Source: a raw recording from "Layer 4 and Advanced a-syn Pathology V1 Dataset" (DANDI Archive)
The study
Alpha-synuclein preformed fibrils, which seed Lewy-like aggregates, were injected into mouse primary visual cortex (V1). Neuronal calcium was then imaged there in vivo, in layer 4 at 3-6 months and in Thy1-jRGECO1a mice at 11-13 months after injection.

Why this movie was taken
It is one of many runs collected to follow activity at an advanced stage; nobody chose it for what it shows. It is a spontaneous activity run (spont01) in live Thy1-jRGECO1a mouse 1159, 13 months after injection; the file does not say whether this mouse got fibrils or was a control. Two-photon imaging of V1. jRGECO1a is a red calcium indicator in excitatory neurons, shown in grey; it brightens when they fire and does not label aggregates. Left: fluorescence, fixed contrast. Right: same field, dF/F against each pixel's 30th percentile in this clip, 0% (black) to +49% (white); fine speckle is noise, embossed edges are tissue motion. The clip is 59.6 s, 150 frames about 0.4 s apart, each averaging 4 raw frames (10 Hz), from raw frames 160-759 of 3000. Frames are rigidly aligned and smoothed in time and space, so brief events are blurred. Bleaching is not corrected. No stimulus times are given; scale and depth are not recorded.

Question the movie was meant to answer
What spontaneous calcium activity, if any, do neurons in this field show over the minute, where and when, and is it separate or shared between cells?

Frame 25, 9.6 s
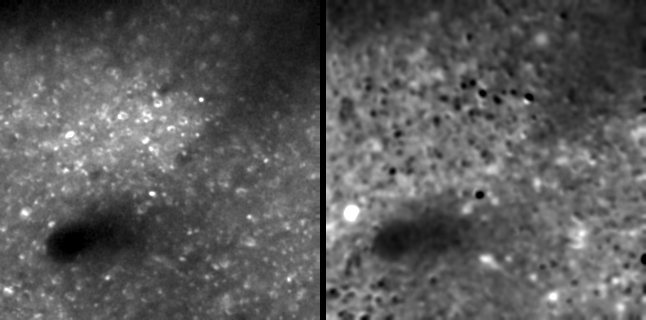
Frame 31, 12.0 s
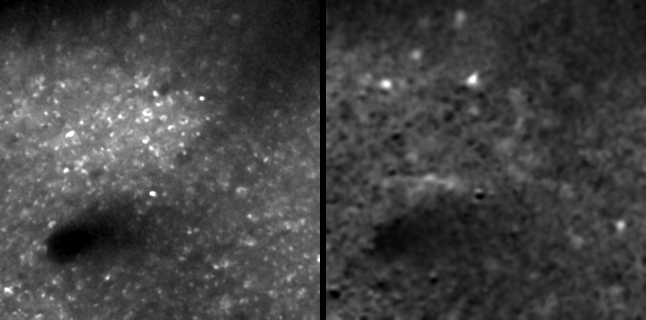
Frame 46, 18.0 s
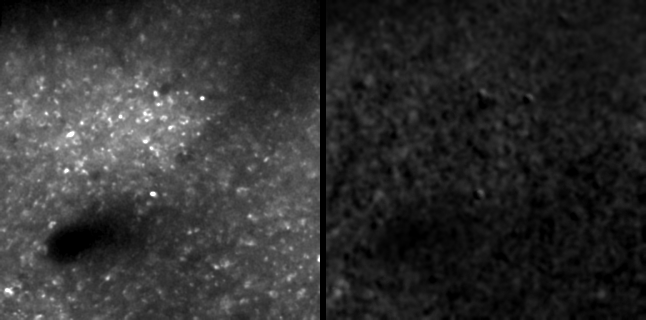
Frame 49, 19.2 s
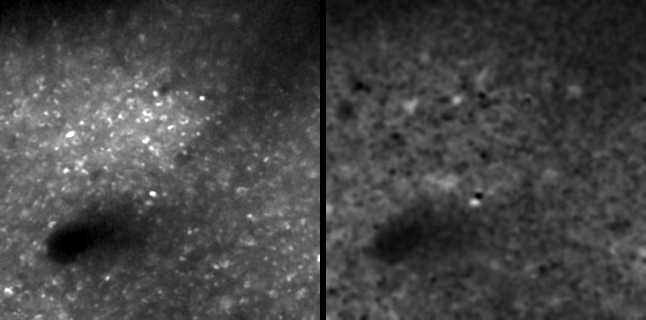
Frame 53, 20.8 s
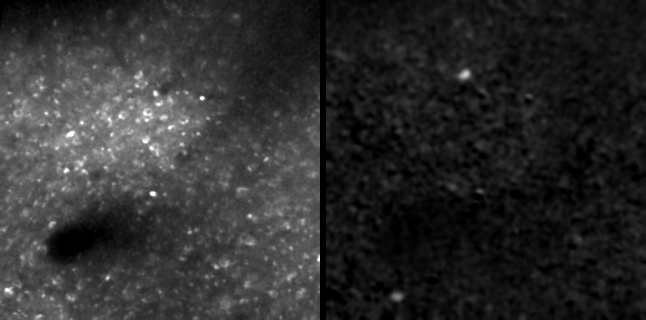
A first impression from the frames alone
One pair of neurons repeatedly fires together. Both somata are strongly active at 3.2, 41.2 and 58.8-59.6 s and weakly at 52.0-52.4 s, while most neighbours stay quiet. The stronger partner changes between 3.2 and 41.2 s. One of them fires without the other at 32.0 and 54.0 s. Repetition in separate episodes makes chance overlap less likely than strong, non-exclusive common input. A direct connection is only a guess, and a shared out-of-plane process or neuropil contamination is unlikely to explain two compact somata that fill in on direct fluorescence.

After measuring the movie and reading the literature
Two nearby neurons repeatedly light up together
In one minute of spontaneous activity in one mouse's visual cortex, two nearby nerve cells had their strongest calcium signals at the same three times (about 3, 41 and 59 seconds) while 37 neighbouring bright spots stayed quiet, but one of the two also lit up twice without the other, and what drives them is unknown.

The decisive test, whether these two cells overlap more than others over the full 3000 raw frames, cannot be run here. Neither can any test of cause. What follows rests on one pair, in one minute, with three strong joint events.

Two compact cell bodies in the soma-rich patch of this V1 field share their strongest activity. Both fill in on direct fluorescence and rise together at 2.8-4.4, 40.8-41.6 and 58.8-59.6 s. Cell A is stronger in the first and last events, B in the middle one. B is active without A at 32.0 and 54.0 s. Two corrections to the first reader: a weaker joint event near 22 s was missed, and the 52 s event is staggered, A being up at frame 129 and B peaking at frame 131.

The coupling is selective. Of 37 neighbouring bright spots, none exceeds 0.15 dF/F in any of the three episodes. The correlation is 0.79, at most 0.33 after time shifts, and 0.74-0.77 once shared population signals are removed. It stays at 0.78-0.83 for six measurement settings, and at 0.70 or more when any one episode is left out.

Trivial causes fit badly. A scan ghost or shared process would not reverse its ratio or let B fire alone. Focus slips at the first and last events but not at 41 s, and neighbours do not follow. In another run of this mouse the same test flagged four scattered sites at focus drops, showing what the artefact looks like. Frame averaging and smoothing widen overlap and hide short lags, but should not pick out two cells.

Chance is not excluded. Nine of 7116 pairs have higher correlation, several of them sharing a single event. Some pair reaches three coincidences in 12-32% of shuffles, and this correlation in 27% of shuffles over all sites with an event. Among sites with two or more events that falls to about 1%, a subset chosen afterwards. With all three episodes removed only 0.41 remains, against a shift maximum of 0.32.

Shared, non-exclusive drive is my best reading (about 65%), by inference: movement, arousal, light or local input could supply it. The coactivity is confirmed, the mechanism only partly supported.

Repeatedly coactive cells are well described in mouse V1 spontaneous activity (PMC8376248), which leaves only a new example. In a fibril model, S1 pairwise correlations rose during whisking but not at rest (PMC8643497); here injection is unknown and the pair appears in no other movie, so nothing links it to pathology.

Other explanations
1. Chance overlap of two active cells: about 17%. For: shuffles of 12%, 32% and 27% above. Against: requiring at least two events per ROI (32 ROIs, 494 pairs) the whole-trace shuffle reaches this r in 1.0% of runs, and at least three events (16 ROIs, 120 pairs) 1.2%; 5 and 6 of the 500 draws happened to give A and B the same shift, which by itself restores the pair, so those figures are upper bounds. These event thresholds were chosen after seeing the pair.
2. Behaviour- or light-locked drive: a form of shared drive, included in the 65%, not separable from local input. Not a field-wide one: r with population mean is about -0.05 and 0 of 37 neighbours join.
3. Direct synaptic link as sole cause: about 8%, untestable at 0.4 s with temporal smoothing.
4. Focus or tissue motion: about 3%. For: image similarity is low at frames 9-10 (0.942-0.945; 5th percentile 0.941) and 150 (0.940). Against: normal at 41 s (0.975-0.977), r with similarity only -0.25 and -0.19, 0 of 37 neighbours brighten. The same analysis does expose such an artefact in rec_16238463.
5. Neuropil spill, scan ghost or one shared process: about 3%. Against: annulus subtraction barely changes r (0.83 without, 0.79 with); ratio reverses; B fires without A; A decays more slowly in event 1 (0.20 vs 0.06 at frame 13); no bridge in the correlation map.
6. Processing, averaging or excerpting: it cannot well produce two isolated cells; smoothing over neighbouring frames widens overlap and hides lags under about 0.4-0.8 s, and a 60 s excerpt of a 300 s run limits the repeats. About 4% that the apparent synchrony is mostly that.
7. Fibril effect: no evidence either way, injection unknown.

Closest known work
Nearest: PMC8376248 (opened, passages): two-photon imaging of spontaneous activity in mouse V1 layer 2/3; pairwise coactivation against circular shifts defines ensembles that can last for weeks. Same phenomenon and same kind of test; differs in GCaMP6 mice, many cells, repeated sessions. Left as new here: only one more example, in an aged Thy1-jRGECO1a mouse of unknown injection.
PMC8643497 (opened, passages): striatal alpha-synuclein fibrils, S1; pairwise correlations raised during whisking, unchanged while stationary. Differs in area, route, and population averages with controls.
PMC6658836 (opened, passages): adjacent rat S1 neurons show varied spike correlations, mostly outside monosynaptic timing, put down to afferent input. Anaesthetised rat, patch recording.
PMC9197391 (not opened, abstract): coactivated V1 slice neurons increase correlated activity. PMC6181368 (not opened, abstract): the Thy1-jRGECO1a mice.

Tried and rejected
Registration of the pair's field to four of the other movies: best match 0.20 around the pair versus 0.99 for the main movie's first-versus-last control; the vessel region gave 0.31 in rec_16238463, hardly above 0.27 in another mouse. rec_16238559 was not included in the registration.
Raw r ranking: not usable alone. A-B is beaten by 9 of 7116 pairs, several of which share a single event, and r reaches 0.97 in a motion-prone movie.
rec_16238463: seven pairs with three coincidences, from four ROIs 22-224 px apart; their events fall at drops of image similarity and frames show embossing, so I treat them as motion/focus.
Lag order: A exceeds B at frame 8 (0.32 vs 0.16), B exceeds A at frame 103 (0.15 vs 0.10), equal at frame 148: no consistent leader.
Not possible: the first reader's check on all 3000 raw frames.

